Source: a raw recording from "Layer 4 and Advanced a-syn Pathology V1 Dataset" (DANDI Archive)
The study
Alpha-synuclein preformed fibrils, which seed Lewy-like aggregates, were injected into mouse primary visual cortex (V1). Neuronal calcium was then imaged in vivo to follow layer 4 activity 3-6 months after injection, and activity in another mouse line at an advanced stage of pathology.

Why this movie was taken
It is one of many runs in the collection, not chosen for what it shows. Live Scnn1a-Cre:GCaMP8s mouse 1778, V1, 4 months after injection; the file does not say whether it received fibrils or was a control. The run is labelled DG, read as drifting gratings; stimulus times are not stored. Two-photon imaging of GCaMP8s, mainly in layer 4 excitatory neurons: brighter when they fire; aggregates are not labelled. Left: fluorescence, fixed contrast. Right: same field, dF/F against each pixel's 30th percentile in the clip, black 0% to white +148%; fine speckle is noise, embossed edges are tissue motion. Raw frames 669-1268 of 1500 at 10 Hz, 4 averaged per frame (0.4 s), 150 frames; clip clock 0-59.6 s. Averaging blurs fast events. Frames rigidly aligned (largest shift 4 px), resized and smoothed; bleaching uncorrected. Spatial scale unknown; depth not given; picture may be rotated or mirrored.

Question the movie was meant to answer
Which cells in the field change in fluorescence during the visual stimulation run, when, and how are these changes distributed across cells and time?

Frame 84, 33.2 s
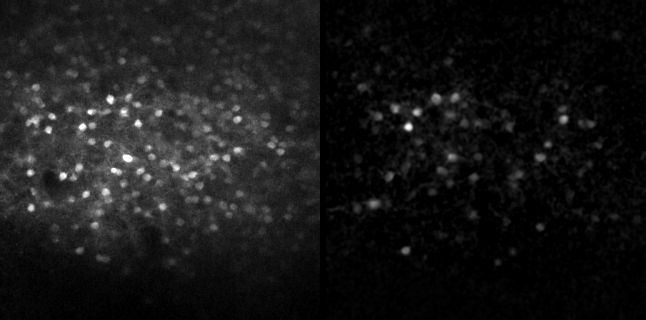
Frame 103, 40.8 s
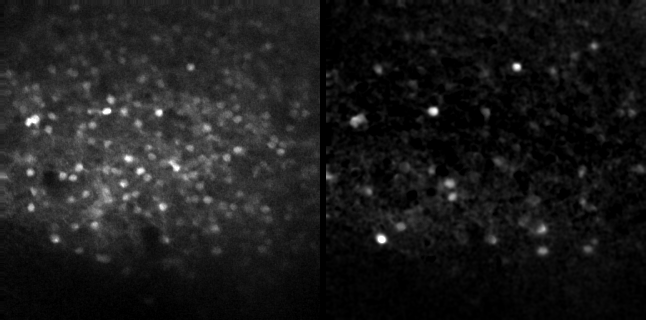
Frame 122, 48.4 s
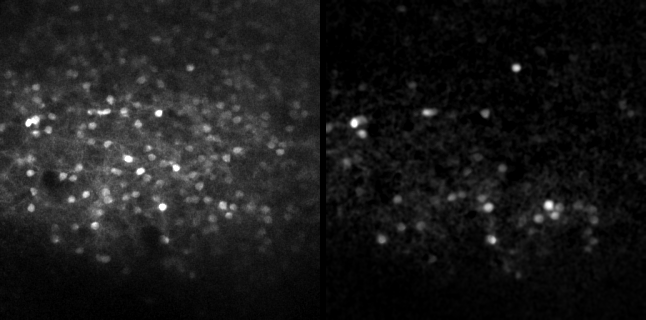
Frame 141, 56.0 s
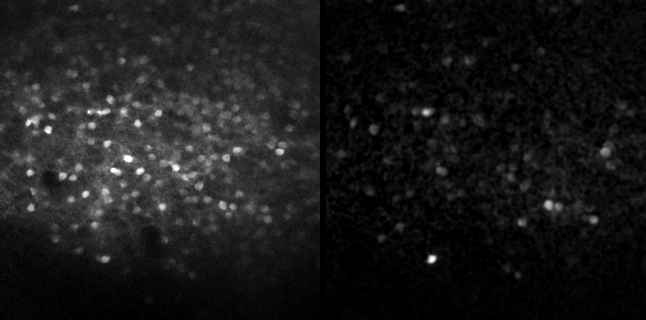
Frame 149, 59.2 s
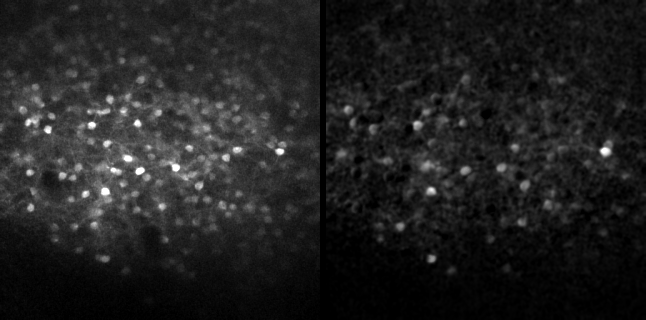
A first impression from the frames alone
Activity changes from rapid turnover to a persistent set of cells after about 37 s. Seen: in the first half most strong responses last one to a few seconds and the leading cells keep changing. After about 37-38 s several separated neurons stay intense for many seconds at once, and the lower part of the band stays raised while much of the upper tissue goes dark. Established: GCaMP8s clearance alone is too fast to hold signals this long, so repeated firing is likely. Inference: arousal, locomotion or a change of stimulus block could move the network into a persistent mode; synuclein-related hyperexcitability cannot be assessed because treatment is unknown. Motion texture at 36.4-38.8 s fits either a behavioral change or a depth/tilt shift that exposed new cells.

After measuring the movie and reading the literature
More visual neurons stay active after 37 seconds
About 37 seconds into one recording of a mouse's visual cortex, the pattern of active neurons changed within a few seconds, and 27 of 198 measured cells then stayed bright for six seconds or longer, compared with 9 or 10 before; the cause was not recorded.

Two points go against a clean reading. The fine image structure far from any changing cell shows its largest short-term change at the same moment as the event (0.974 against 0.988-0.993 elsewhere), so a small depth shift may accompany it. And the cells that go quiet, 20 of 198, are no more than chance would give.

What is seen is still clear. Near frame 93-95 the population pattern splits in two. A split at frame 95 explains 16.8% of variance over 198 cells; independent shifting of traces gives at most 12.4%. The count rising by more than 0.2 is 32 of 198, against at most 27 by chance. Cells with a response of at least 6 s number 10, 9 and then 27 of 198, an increase larger than any of 300 shuffles. "Turnover to persistence" is too stark: some early cells were also persistent, and risers join one after another from about 35 to 50 s. Their mean signal falls by 58 s, without a return to the old pattern.

A depth change alone fits poorly with staggered onsets, separate decays, unchanged contrast of quiet cells and little sideways movement. I keep it at about 20%, since no z-stack exists.

The movie carries a 4.0-s rhythm, probably the stimulus cycle. Its timing carries over the switch: patterns 12-32 s apart correlate about as well across it as within the first part. That makes a halt in stimulation unlikely, but not a change in which gratings were shown (about 25%). A change in arousal, running or gaze is my leading explanation (about 45%), but it is inference; the cause is untested. I withdraw an earlier point that the shared rhythm weakened specifically after the switch, since equally weak spells came before.

None of the 5 other movies opened shows the rise in long-lasting cells beyond its null. Fibril treatment is unknown, so no synuclein claim is possible. This is one event, in one mouse and one plane, within a 60-s excerpt.

The record does not report it, and no paper from the dataset was found. The nearest opened paper, PMC9481246, already shows abrupt population transitions tied to pupil and running; PMC11289260 shows more sustained V1 responses in locomotion. What remains is one further instance with cause unmeasured. Running, pupil, stimulus logs and a z-stack would decide it.

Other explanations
1) Change of stimulus content (direction, size, position) on the same 4-s clock, about 25%. For: spatial bias toward the lower band, stimulus identity not stored. Against: persistence over several cycles and staggered onsets. The needed test, aligning to stimulus identity, cannot be run. 2) Depth or tilt shift as the main cause, about 20%. For: largest adjacent change in quiet-pixel structure at frame 93, both upper and lower field, even >14 px from changing cells (0.974); motion texture near 37 s. Against: at that same mask, post blocks match the first block as well (0.990-0.992) as pre blocks do (0.981-0.989); looser masks do not show this as clearly (0.969-0.983 vs 0.981-0.982). Lateral shifts 0.15 px or less. Quiet-ROI contrast unchanged: median -1.4%, IQR -7 to +6%. Onsets spread over ~15 s. A small shift may well coexist; a z-stack is needed. 3) Independent slow cells by chance, under 3%: checks. 4) Sensor clearance or saturation: neither can start new responses at 40-50 s; the strongest risers are unsaturated. 5) Synuclein-related hyperexcitability: untestable, treatment unknown. The remainder, under 10%, is combinations or other causes.

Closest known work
PMC9481246 (passages opened) is nearest: mouse population activity showed a distinct transition between two behavioural states tied to pupil and running, and response similarity to repeated stimuli fell with behavioural change. Same: abrupt population switch during stimulation. Differs: electrophysiology, natural movies, behaviour measured, mostly raised setpoints. Left as new: only this calcium-imaging instance with a rise in 6-s-or-longer bouts, cause unmeasured. PMC11289260 (passages opened): V1 responses become more sustained during locomotion, but for 1-s stimuli and sub-second dynamics, so only analogous. PMC5030095 (passages opened): locomotion modulates L4 excitatory cells as it does L2/3. PMC8643497 and PMC11785254 (passages opened): synuclein-related circuit change; no within-run switch in passages read. PMC8397766 (abstract only): grating responses stable across sessions.

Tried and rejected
Chance from slow cells: rejected. My own earlier idea that the shared 4-s neuropil rhythm weakens specifically after the switch: dropped, because equally low values occur before (0.010 at frames 23-52). Overall neuropil fluctuation is lower in most windows after the switch (SD 0.035-0.049, then 0.064, against 0.055 minimum before), but this was not tested against a null. My earlier word 'reversible': dropped, since the final pattern does not match the old one. 4-s phase agreement (R 0.80 to 0.17, then 0.54): window-edge sensitive, not used. Additive stimulus-light leak: unlikely, since the 4-s amplitude scales with brightness (0.4 in dark zone, 5.4 in band). Averaging, projection and excerpting: traces come from the left panel, so the right panel's percentile baseline did not create the event. Four-frame averaging merges brief events and can lengthen bouts, but equally throughout, so it cannot by itself create a change at 37 s. The single plane cannot separate depth change from activity with certainty. The 60-s excerpt of a 150-s run hides whether such switches recur or follow a stimulus block. rec_16239264 and rec_16239258 mainly show cells falling silent (27 of 223 and 34 of 209), with quiet-ROI contrast down 8.5% and 14.8%, so focus or baseline change may contribute; not counted as repeats.

